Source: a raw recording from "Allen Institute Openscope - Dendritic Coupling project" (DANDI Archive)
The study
Two depths of a visual cortical area are imaged at once in awake, head-fixed mice free to run on a wheel, to ask whether coupling between apical dendrites and cell bodies depends on how well visual input matches predictions. Mice were habituated to Gabor sequences and natural movies, whose patterns were violated in later sessions.

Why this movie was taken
It is one excerpt of many recordings, not chosen for its content, from a session with reversed playback. Male mouse 644972 (Rbp4-Cre;Camk2a-tTA;Ai93, 162 days), area PM, two-photon GCaMP6f in layer 5 pyramidal neurons (brighter when calcium rises). Left: nominal 24 µm, aimed at apical dendrites; right: nominal 288 µm, aimed at cell bodies. Contrast is fixed but set separately per panel; bright cells can ghost at the same spot in the other panel. Motion-corrected and denoised by the authors; 3 raw frames (9.5 Hz) averaged per frame, about 0.31 s apart, 0 to 50.11 s. Scale not recorded. Movies: 'Touch of Evil' forward then reversed 0.7-9.7 s; 'worms' reversed 10.7-19.7 s; 'worms' forward 20.7-29.7 s; 'Touch of Evil' reversed then forward 30.7-39.7 s; 'flower' reversed 40.7-49.8 s; 1 s blanks between. Recorded running speed 0 cm/s throughout.

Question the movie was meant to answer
Which structures in each plane change brightness, when, and is there any relation to the other plane or to movie content and direction?

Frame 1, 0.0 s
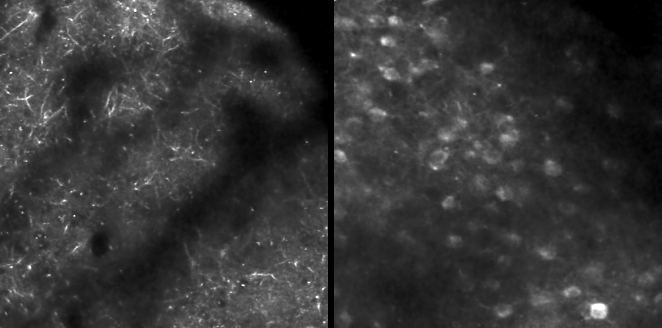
Layer 5 pyramidal neurons in visual area PM are being filmed at two levels. Their cell bodies lie in the deeper plane, and their apical dendrites climb toward the pia and branch into tufts in the shallow plane. In other work, feedback from higher areas arrives largely on these tufts while feedforward drive lands mostly nearer the soma. Back-propagating spikes and dendritic calcium spikes can link the two, and the experiment asks whether that link changes when familiar clips run in the wrong direction.

In the shallow plane, GCaMP6f picks out short branch segments and puncta, probably tuft branches cut lengthwise or crosswise, with some puncta possibly spines or axons. Broad dark bands between them fit surface vessels that absorb light. In the deeper plane, several somata appear as rings because the indicator is largely kept out of the nucleus, amid hazy neuropil. One soma far from the main cluster is much brighter, through either recent spiking or heavy expression.

The mouse is stationary and the first clip of this excerpt has not begun. The excerpt starts partway through a longer session, however, so cells may still carry activity from whatever came just before, and this is not a rested baseline. Resting fluorescence mixes expression with calcium, so one frame cannot show which cells are active, nor which tuft belongs to which soma.

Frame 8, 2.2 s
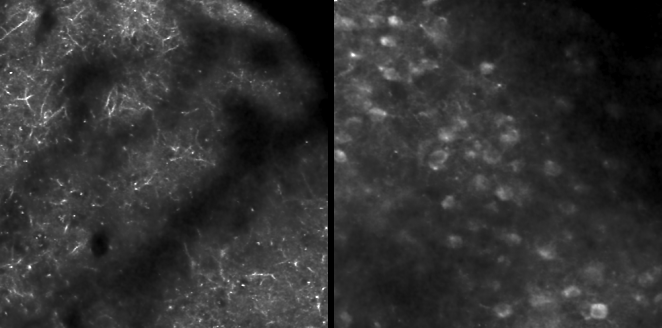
Individual layer 5 neurons are firing in separate, brief bursts rather than as a synchronized population. The isolated bright soma loses much of its GCaMP6f signal by 0.6 s, is bright again at 1.3 s, then fades by 1.9 s. This settles the earlier ambiguity: much of its brightness was calcium from recent spiking, probably on top of strong expression. Within the main cluster, one soma flares at 0.3 s and is back near its starting level by 0.6 s, while another, set apart from the cluster, only dims, as if clearing calcium from a burst before the excerpt began. Falls over a few hundred milliseconds suit calcium extrusion and buffering as read by this fast indicator.

The cluster flare precedes the clip at 0.7 s, so that clip did not drive it; it could be spontaneous or a late effect of whatever was shown before. The bright soma's second rise follows onset, but it was already active, so a visual response cannot be claimed.

Tuft branches mostly hold steady. At 1.3 s two shallow points at the field's edge flash as the isolated soma and a faint edge soma rise, but no branch-wide transient follows. Shallow neuropil dims slightly by 2.2 s.

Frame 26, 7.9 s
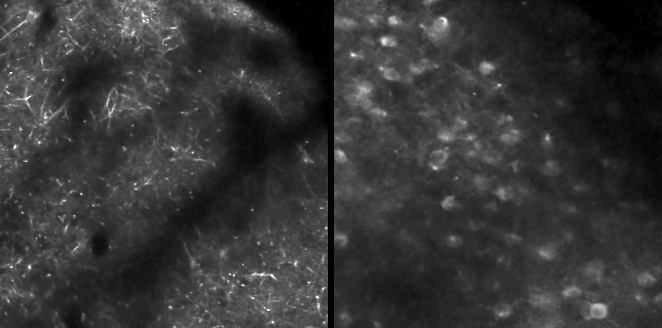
One layer 5 neuron has now fired a strong burst, and several tuft branches lit up with it. A soma below the main cluster is at baseline at 5.4 s, rises at 5.7 s, saturates the display at 6.0 s along with its proximal dendrites, and is only modestly raised at 6.9 s. Separate shallow segments, laterally offset from that soma, rise at 5.7 s, peak at 6.0 s and are near baseline by 6.6 s. The offset argues against ghosting. They are probably pieces of one tuft, perhaps this neuron's, filled by back-propagating spikes, a dendritic calcium spike, or both. Both compartments start within one sample, so neither can be said to lead, and one coincidence does not prove they belong to the same cell.

Coupling is weak or absent in other events. A soma saturates at 3.8 s without a clear shallow partner, and when the isolated soma bursts at 6.6 s a spot and a branch offset from it brighten only weakly. At 7.9 s a long, thin shallow dendrite lights up in the same frame as an outlying soma, although other somata are active too. The large burst falls during the clip's second half, probably the reversed part, but a single event cannot establish direction preference.

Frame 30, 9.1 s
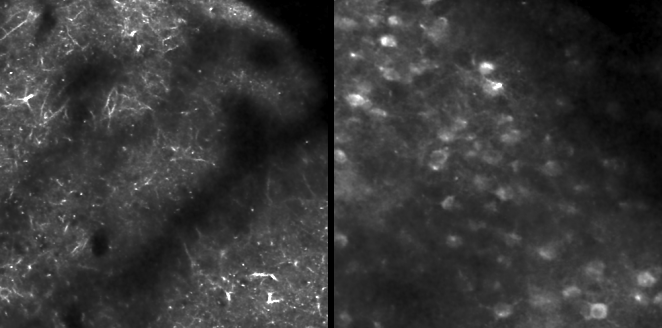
Layer 5 neurons are now firing in overlapping but staggered bursts, and several tuft branches join only at the end. One soma in the upper cluster flares at 8.2 s and stays bright through 8.8 s, fading only partly by 9.1 s. That outlasts the earlier transients and suggests continued spiking. A second soma at the cluster's edge climbs from 8.5 s. At 9.1 s the first cell's immediate neighbour lights up with an adjoining process, as does a soma near the isolated bright one.

Only one short shallow segment brightens clearly when the first soma flares. At 9.1 s, however, separate shallow groups glow within a single frame, probably parts of one or more tufts, as somata newly activate below. That timing fits dendrite–soma coupling, but with several candidates no pairing is possible. One brightened branch lies almost above the edge soma, so ghosting may contribute there. The activity comes late in the clip, probably during reversal, but could be spontaneous.

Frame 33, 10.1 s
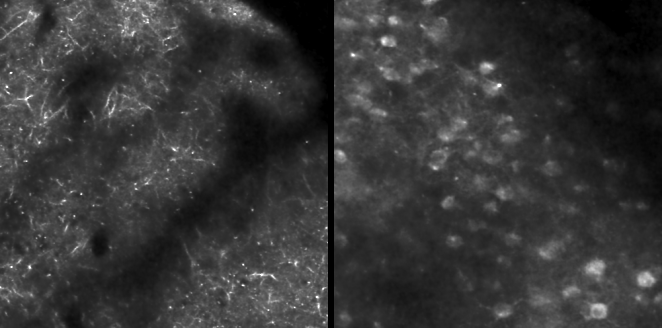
Most of the late-clip burst is ending as the screen goes blank, while calcium clears from the active cells at different rates. The soma at the cluster's edge dims by 9.5 s and is near baseline by 9.8 s. The upper pair stays bright through 9.5 s and then fades, leaving a small bright spot beside the lower soma. The separate shallow groups persist through 9.5 s and fall together at 9.8 s, suggesting a shared event, perhaps in one tuft.

The shallow branch above the edge soma is still bright after that soma has faded, so ghosting alone cannot explain it, as I had allowed.

Activity also moves to other cells: the neighbour of the isolated bright soma peaks at 9.5 s, and another nearby soma rises at 9.8–10.1 s. A shallow branch beside a dark vessel flashes only at 9.5 s. Because the clip ended at 9.7 s, the decline could reflect lost visual drive and the late rise an offset response, but spontaneous firing explains both equally well.

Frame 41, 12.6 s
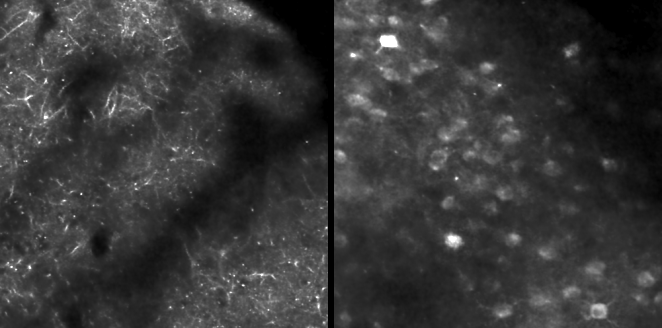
Layer 5 firing has passed to a different set of neurons, still one after another rather than as a population volley. Of two somata bright in the lower group at the blank, one clears calcium by 11.0 s while the other falls only partly and flares again at 11.7 s. After reversed "worms" starts at 10.7 s, somata at two edges of the deep field brighten by 11.3 s, then another below the main cluster at 11.7–12.3 s. A previously dark, outlying cell appears at 12.3 s. At 12.6 s an upper soma saturates and one below the cluster brightens strongly, probably through high-frequency bursts.

The clearest cross-plane match is a deep punctum that starts rising during the blank at 10.4 s and peaks at 10.7 s with two short shallow segments beside a vessel; all three flash together again at 12.3 s. They lie well apart across the field, so ghosting is unlikely. The punctum may be an apical trunk cut crosswise, belonging to a neuron whose soma lies deeper, with the segments as part of its tuft. The big somatic bursts have little comparable tuft partner, though their tufts may lie outside this thin plane.

The staggered timing argues against a shared onset response; selectivity for later images or spontaneous firing both fit.

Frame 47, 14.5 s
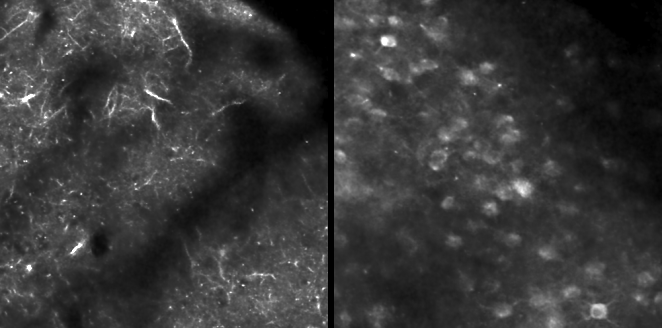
Layer 5 tufts now show their clearest activity so far, with a soma lighting up on the same schedule. At 14.2 s several long, separate shallow branches start to glow while a soma at the cluster's edge begins to rise, and by 14.5 s both are much brighter. The shared two-step rise, with branches well offset from the soma, is what one neuron's tuft invaded by back-propagating spikes or a dendritic spike would produce. The pairing is only probable: a neighbouring soma was already active from 13.9 s, and another upper soma brightens at 14.5 s, just as further shallow groups appear, including one beside the round dark vessel.

Earlier, a different set of shallow segments peaks at 12.9 s, is still partly bright at 13.2 s and is gone by 13.9 s, with no clear new somatic burst. Its cell may lie outside the deep plane, or the saturated upper soma may hide renewed firing. That soma fades only after 13.6 s, whereas the one below the cluster has lost about half its signal by 13.2 s and most of it by 13.9 s.

All this falls mid-clip in reversed "worms", without establishing a visual cause.

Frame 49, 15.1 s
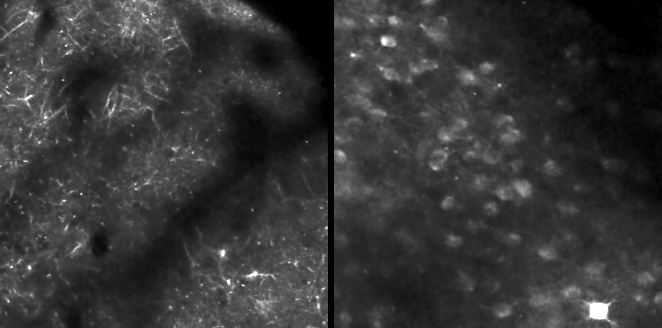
The previous coordinated tuft event is ending while the isolated soma, far from the main cluster, fires a much stronger burst. At 14.5 s it is a ring; by 14.8 s it saturates, and at 15.1 s its proximal dendrites fill too, so spiking probably continues. Two shallow spots and a short branch near the point above it brighten at 14.8 s and stay bright at 15.1 s. They are offset from the soma, which argues against ghosting. Nearby tuft parts of this neuron, invaded from the soma or generating dendritic spikes, would explain the match, though the branch was already faintly visible.

The long branches lit earlier dim by 14.8 s and are largely gone by 15.1 s, while the edge soma holds until 14.8 s and then falls. Thin dendrites, with more membrane per volume, can clear calcium faster than a soma, so this lag is compatible with the proposed pairing but does not prove it. The branch beside the round vessel also fades.

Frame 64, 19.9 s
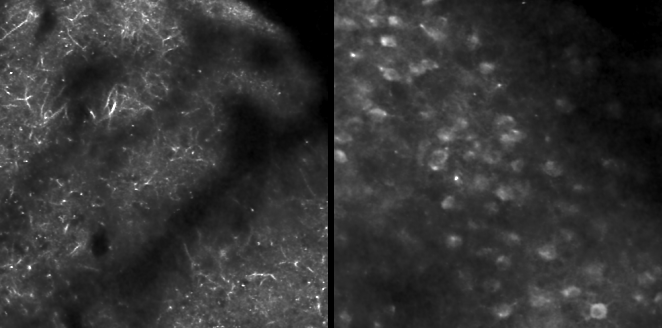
Layer 5 activity now shows that somatic bursting and tuft signal need not go together in the isolated neuron. Its soma partly clears calcium by 15.8 s, refills along with its proximal dendrites at 16.7 s, probably from renewed spiking, and is back to a dim ring by 18.3 s. The shallow spots near the point above it are gone by 15.8 s and do not return with this second burst, although the soma again saturates the display. Either the spiking was too slow to invade the tuft, or the tuft belongs to another cell.

A neighbouring set of structures flashes at 18.3 s while that soma is quiet: a different spot close to one of the earlier pair, the adjoining part of the short branch, and a curved branch. They probably belong to another neuron, so they do not count against the pairing.

Elsewhere, a small structure between somata rises at 18.0 s and peaks at 18.3 s in step with branches at the upper shallow field, and an upper cell follows at 18.6–18.9 s.

At 19.9 s, just after the clip ends, the deep punctum and the two vessel-side segments flash together again, as at 10.7 and 12.3 s. The repetition makes a trunk–tuft link likely, and those earlier flashes followed no clip end, so an offset response is unlikely.

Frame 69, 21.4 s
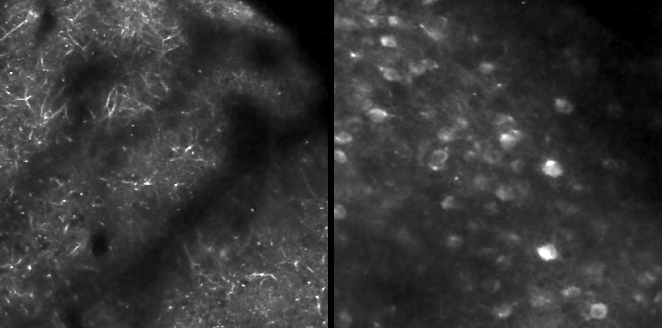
Several layer 5 neurons are active within about 0.7 s of forward "worms" beginning at 20.7 s, but not all start from rest. Two neighbouring somata at the near edge, which also rose together at 3.2 s, were already slightly raised in the blank at 20.2–20.5 s and peak at 21.1 s. A soma below the main cluster jumps from baseline to saturation at 21.1 s, probably in a high-frequency burst. By 21.4 s the pair fades, but the first soma stays saturated, joined by another saturated soma beyond the cluster, a cluster soma and a faint outlying cell. This stagger could reflect different preferred images or latencies; chance firing remains possible on one trial.

Two groups of tuft segments, offset from the saturated soma, also jump from baseline at 21.1 s and keep most of their signal at 21.4 s. Their onset matches that soma rather than the edge pair, which was rising earlier and whose joint flare at 3.2 s left these segments dark. They are probably pieces of its tuft, on one event. No comparable tuft signal accompanies the somata that join at 21.4 s.

The deep punctum and vessel-side segments stay bright at 20.2 s and dim by 20.5 s, strengthening the proposed trunk–tuft link.

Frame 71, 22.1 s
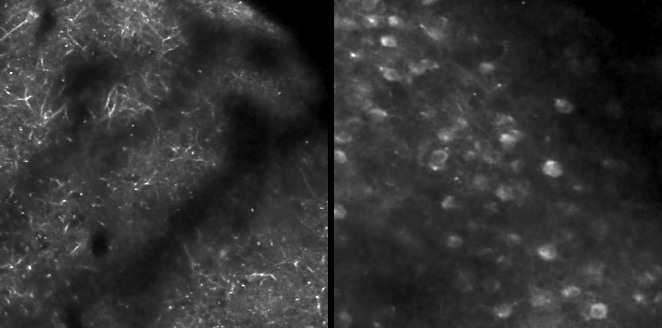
The burst after onset in the layer 5 neurons is ending at a different time in each cell, and no new volley replaces it as forward "worms" continues. The soma below the main cluster, saturated since 21.1 s, loses about half of its excess signal by 21.7 s. The one beyond the cluster is still saturated at 21.7 s, and the cluster soma, the outlying cell and a soma at the near edge are at their brightest then; all fall partly by 22.1 s, though the edge soma and the one beyond the cluster remain well raised. Staggered offsets suggest that each neuron stopped at its own time, with calcium extrusion and buffering then clearing the signal.

The shallow branches near the centre drop sharply between 21.4 and 21.7 s, ahead of the soma below the cluster, and no tuft event accompanies the cells still bright at 21.7 s. A thin dendrite clearing calcium faster than its soma would produce this order, so it remains compatible with that soma as their source.

A transient response to clip onset would fit, but so would chance bursts ending. Only a few small somata brighten faintly by 22.1 s.

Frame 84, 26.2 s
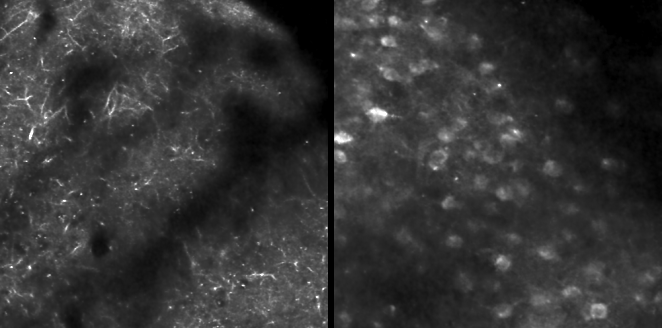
Layer 5 neurons are again firing in short, staggered bursts through the middle of forward "worms". One cluster soma saturates at 23.3 s; as it begins to clear calcium at 24.0 s, its immediate neighbour brightens and a soma at the field's upper edge saturates. At 24.3–24.9 s other cells take over, and by 25.5 s most are quiet. At 26.2 s two somata at the near edge saturate, one with its proximal process, while another brightens below the cluster. This is the same pair that rose together at 3.2 and 21.1 s, so they may share input or tuning. The soma beyond the cluster is elevated again at 22.7–23.0 s, so its onset burst did not end cleanly.

Scattered shallow segments start at 23.6 s, flash at 24.0 s and are gone by 24.9 s, matching the upper-edge soma best, perhaps as one tuft cut at several places. At 26.2 s two short branches brighten near, but offset from, the points above the saturated pair. They stayed dark during the pair's two earlier, weaker flares, so either stronger firing was needed to invade them or they belong elsewhere. The 23.3 s burst has no obvious tuft partner. Different preferred movie images could sequence these cells, as could spontaneous firing.

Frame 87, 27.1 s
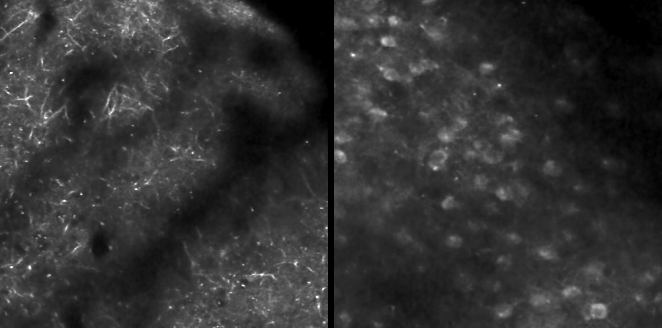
The layer 5 neurons have stopped bursting and are clearing calcium, with no clear new burst in either plane although forward "worms" is still playing. Of the two saturated near-edge somata, the one with the bright proximal process dims first, at 26.5 s. Its neighbour at the very edge stays bright until then and falls mainly by 26.8–27.1 s, so it probably spiked slightly longer. The soma below the cluster fades steadily to a faint ring by 27.1 s, and two outlying somata also dim.

The short tuft branch stays bright through 26.5 s, then drops sharply by 26.8 s. That timing fits the edge soma somewhat better than its neighbour, and quicker clearance in a thin dendrite could explain why the branch falls faster than the soma. One short event cannot prove the pairing, and local dendritic calcium remains possible.

Most other tuft branches hold steady. The lull shows that continuing movie input does not by itself sustain firing in these cells; their preferred images may have passed, or spontaneous bursts may simply have ended.

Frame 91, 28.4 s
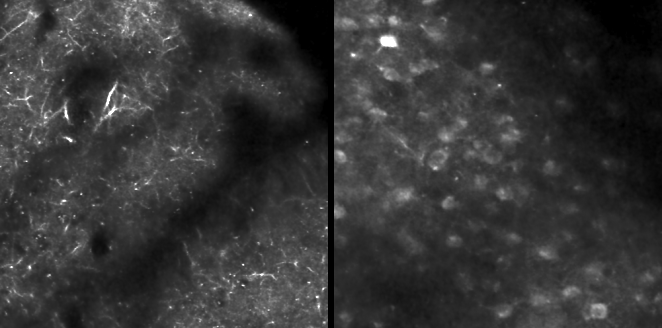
The lull ends as calcium rises together in several tuft branches, a deep dendrite and some dim somata. After little change through 27.7 s, three groups of thick shallow branches around a dark vessel light up at 28.0 s, together with a thin oblique process beside a large ring-shaped soma. By 28.4 s the shallow branches are brighter and the process is lit nearer that soma, which itself hardly changes. The process may be a dendrite passing through the deep plane from a neuron whose soma lies outside it, with the shallow branches as its tuft. One shallow segment lies roughly above the process, so ghosting may contribute there, but not to the other branches.

The branches cannot be said to lead the somata. A hazy soma and a soma at the near edge start to rise in the same frame at 28.0 s and peak at 28.4 s, though the hazy one has covered a smaller share of its rise than the branches have. An upper soma saturates with its proximal process only at 28.4 s, probably through a high-frequency burst, so it fits the branches less well. The cause could be late-clip images or spontaneous firing.

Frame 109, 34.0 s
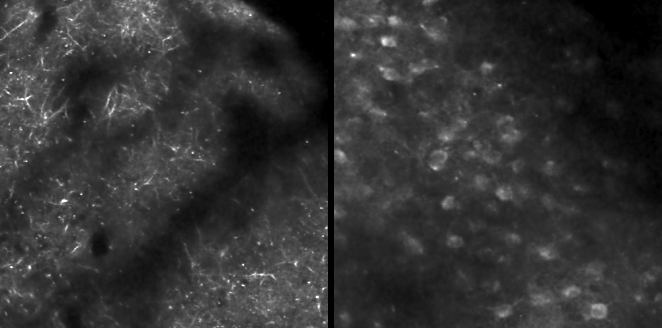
Layer 5 neurons have gone largely quiet, and the tuft event ends together with the deep process proposed as its dendrite. By 29.3 s, the shallow branches around the vessel and the oblique process have both lost most of their extra calcium, while the upper soma is still clearing; it rises slightly again at 30.6 s before settling. The shared rise and fall supports the process–tuft link. The hazy soma drops to about a third of its peak by 29.3 s and stays there, then flares again at 31.2 s without those branches. The edge soma falls with the branches, but it too brightens again, at 33.7 s, without them. Neither is therefore a convincing owner.

Reversed "Touch of Evil" begins at 30.7 s without a visible population volley, so the cluster of bursts after forward "worms" onset was not a general response to any new clip. A single shallow point flashes at 30.2 s, in the blank. At 33.1 s a short shallow segment briefly brightens, while one cluster soma rises modestly and peaks at 33.4 s; their sites are far apart and a link is speculative.

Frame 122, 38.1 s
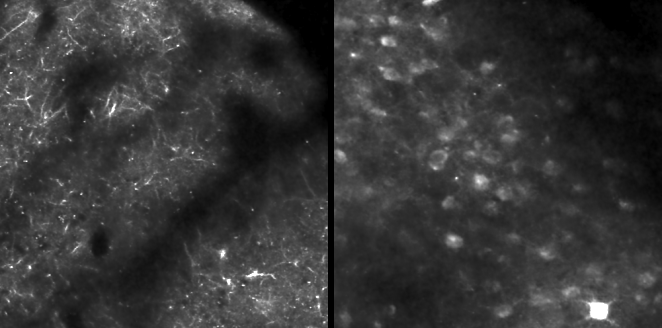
The isolated layer 5 neuron fires its strongest burst since those of 15–17 s, and the shallow structures proposed as its tuft light up with it. Its soma stays a ring through 37.5 s, starts to rise at 37.8 s, then saturates with its proximal dendrites at 38.1 s; two shallow spots and a short branch near the point above it follow the same two steps. These are the structures that lit at 14.8 s, so the match has now repeated. They stayed dark during the saturating burst at 16.7 s and during a modest somatic rise at 35.6 s, which would suggest variable coupling, though another owner remains possible.

At 38.1 s the deep punctum and its two vessel-side segments also flash together, as they did at 10.7, 12.3 and 19.9 s, and a cluster soma brightens. The soma below the cluster peaks at 35.0 s and rises again at 38.1 s. At 35.6 s separate shallow segments flash; a hazy deep patch rises and falls with them, whereas a bright upper-edge soma had begun rising a frame earlier, so either could be the partner.

The burst probably falls in the forward half, but spontaneous firing remains possible.

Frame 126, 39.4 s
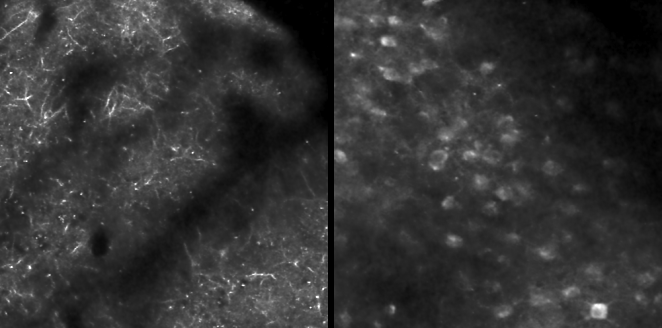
The isolated layer 5 neuron has stopped its strong burst and is clearing calcium, more slowly in the soma than in its proposed tuft. The two shallow spots lose half or more of their signal by 38.4 s and nearly all by 38.8 s, and the short branch drops close to its faint earlier level, while the soma stays near saturation and returns to a bright ring only by 39.1–39.4 s. This repeats the order seen near 15 s of tuft falling before soma. Faster extrusion from thin dendrites would explain it, as would a brief dendritic event followed by continued somatic spiking.

The two segments near the dark vessel lose more than half their signal by 38.4 s, while the deep punctum keeps most of its own until then and clears by 38.8 s. Segments fading slightly ahead of a thicker trunk fits the link proposed from their repeated joint flashes. The cluster soma instead stays fully bright through 38.4 s before dropping at 38.8 s, so it is a weaker match. The soma below the cluster holds until 38.8 s, then clears. Another cluster soma brightens at 39.1 s without a clear tuft partner. All this happens before the clip ends, so loss of the movie cannot explain the decline.

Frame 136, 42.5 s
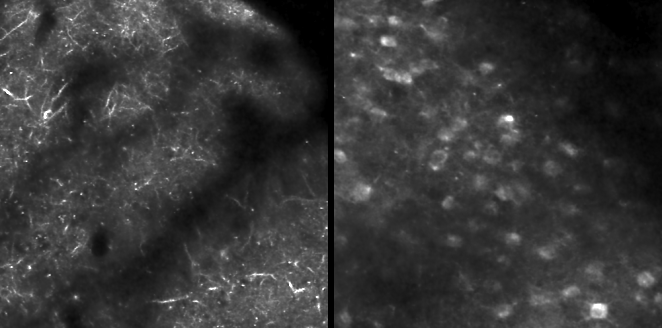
Layer 5 neurons fire during the blank, giving one of the clearest soma–tuft matches yet. At 40.0 s a cluster soma and a thin process next to it brighten together, just as branches at the shallow field's upper edge flare. The process and branches have partly dimmed by 40.3 s while the soma holds, and all are mostly cleared by 41.0 s. The process is probably a dendrite filled during the burst. The lateral offset argues against ghosting, though it could be another neuron's tuft. A second soma then rises at 40.3 s and peaks at 40.6 s, along with a shallow segment at the near edge. This activity needs no movie playing; an offset response remains possible.

Reversed "flower" starts at 40.7 s, too late to explain that second soma; another soma brightens after onset, at 41.0 s. At 41.6–41.9 s the shallow set that flashed at 18.3 s, a spot with a short and a curved branch, lights up again. A dim edge soma near the isolated neuron rises with it, but was quiet at 18.3 s, so the owner remains unknown. At 42.5 s several separate somata burst, one saturating, as several other tuft groups glow. With that many candidates no pairing is possible, and shared drive or chance overlap both fit.

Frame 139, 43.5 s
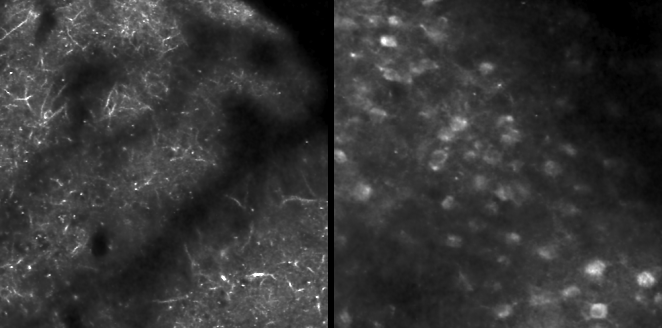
Layer 5 firing passes to a new neuron, whose calcium rise closely matches that of tuft branches in the shallow plane. A soma near the isolated neuron, faint at 42.5 s, brightens at 42.9 s, peaks at 43.2 s and partly clears by 43.5 s. A forked branch and a long curved one beside the broad vessel rise and peak over the same frames, then fall faster: at 43.5 s they keep about a third of their peak signal while the soma keeps over half. Both lie well away from the point above that soma, which argues against ghosting. They are probably parts of its tuft invaded by back-propagating or dendritic spikes, but a single event leaves the pairing provisional.

The earlier bursts end separately: a cluster soma drops by 42.9 s, while the isolated soma clears more slowly to a bright ring. Two further somata peak at 42.9 s, one as far-side branches stay bright before dimming. By 43.2–43.5 s an edge soma and a cluster soma rise, and the spot and short branch of the 41.6 s set brighten again, largely without its curved branch. These handovers fall within reversed "flower", but still fit spontaneous firing.

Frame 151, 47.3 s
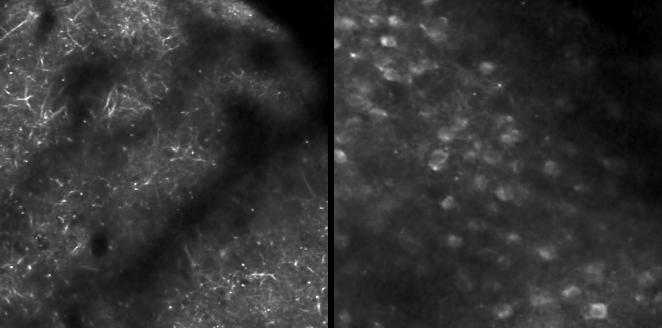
The layer 5 burst is subsiding into a lull midway through reversed "flower", as neurons clear calcium and only isolated cells fire. The soma proposed as the owner of the forked and curved branches loses most of its extra signal by 44.1 s. Those branches were already close to baseline by 43.8 s, so this tuft too clears ahead of its soma, the order seen in the isolated neuron. Faster extrusion from thin dendrites, or somatic spiking that outlasts tuft invasion, would explain it. The other bright soma near that neuron fades more slowly, and the recently raised edge and cluster somata settle by 45.1 s.

Two outlying neighbours then fire in turn, one at 44.1 s and the other at 45.4–46.0 s, and an upper soma flares at 45.4–45.7 s, none with a clear tuft partner. Shallow edge segments flare at 44.4–44.7 s; a deep punctum at the same spot as one of them is probably its ghost.

By 47.3 s both planes are quiet although the clip continues, so visual input alone does not sustain firing; brief events could have been missed.

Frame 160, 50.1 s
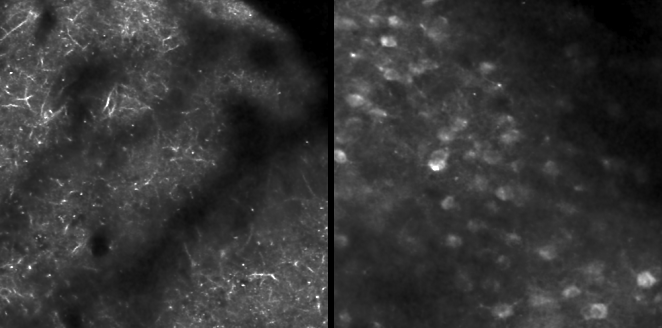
Layer 5 firing resumes before "flower" ends, and the last strong somatic burst coincides with a sharp tuft event. A cluster soma starts rising at 48.2 s, is brightest at 49.5 s and has lost about half its signal by 50.1 s, a slow build-up that suggests repeated spiking. Shallow segments at the far edge rise at 47.9 s and peak at 48.2 s; they start before that soma and match the onset of a dimmer near-edge soma better, though it stays raised after they fade.

A second cluster soma starts to rise at 49.5 s and saturates at 49.8 s, while a thick branch near a vessel and separate segments at the near edge follow the same two steps. All dim by 50.1 s, the branches more completely. Back-propagating or dendritic spikes in one neuron could explain this, and the lateral offset argues against ghosting, but the pairing rests on one event. Only the lower part of what looked like one large ring fills, so two overlapping neurons are likely there.

An outlying soma begins to rise at 49.8 s and is bright at 50.1 s, after the clip. The main burst falls too close to clip end to call an offset response. Across the recording, tuft and soma often rise together but not always, and no consistent direction preference emerges.

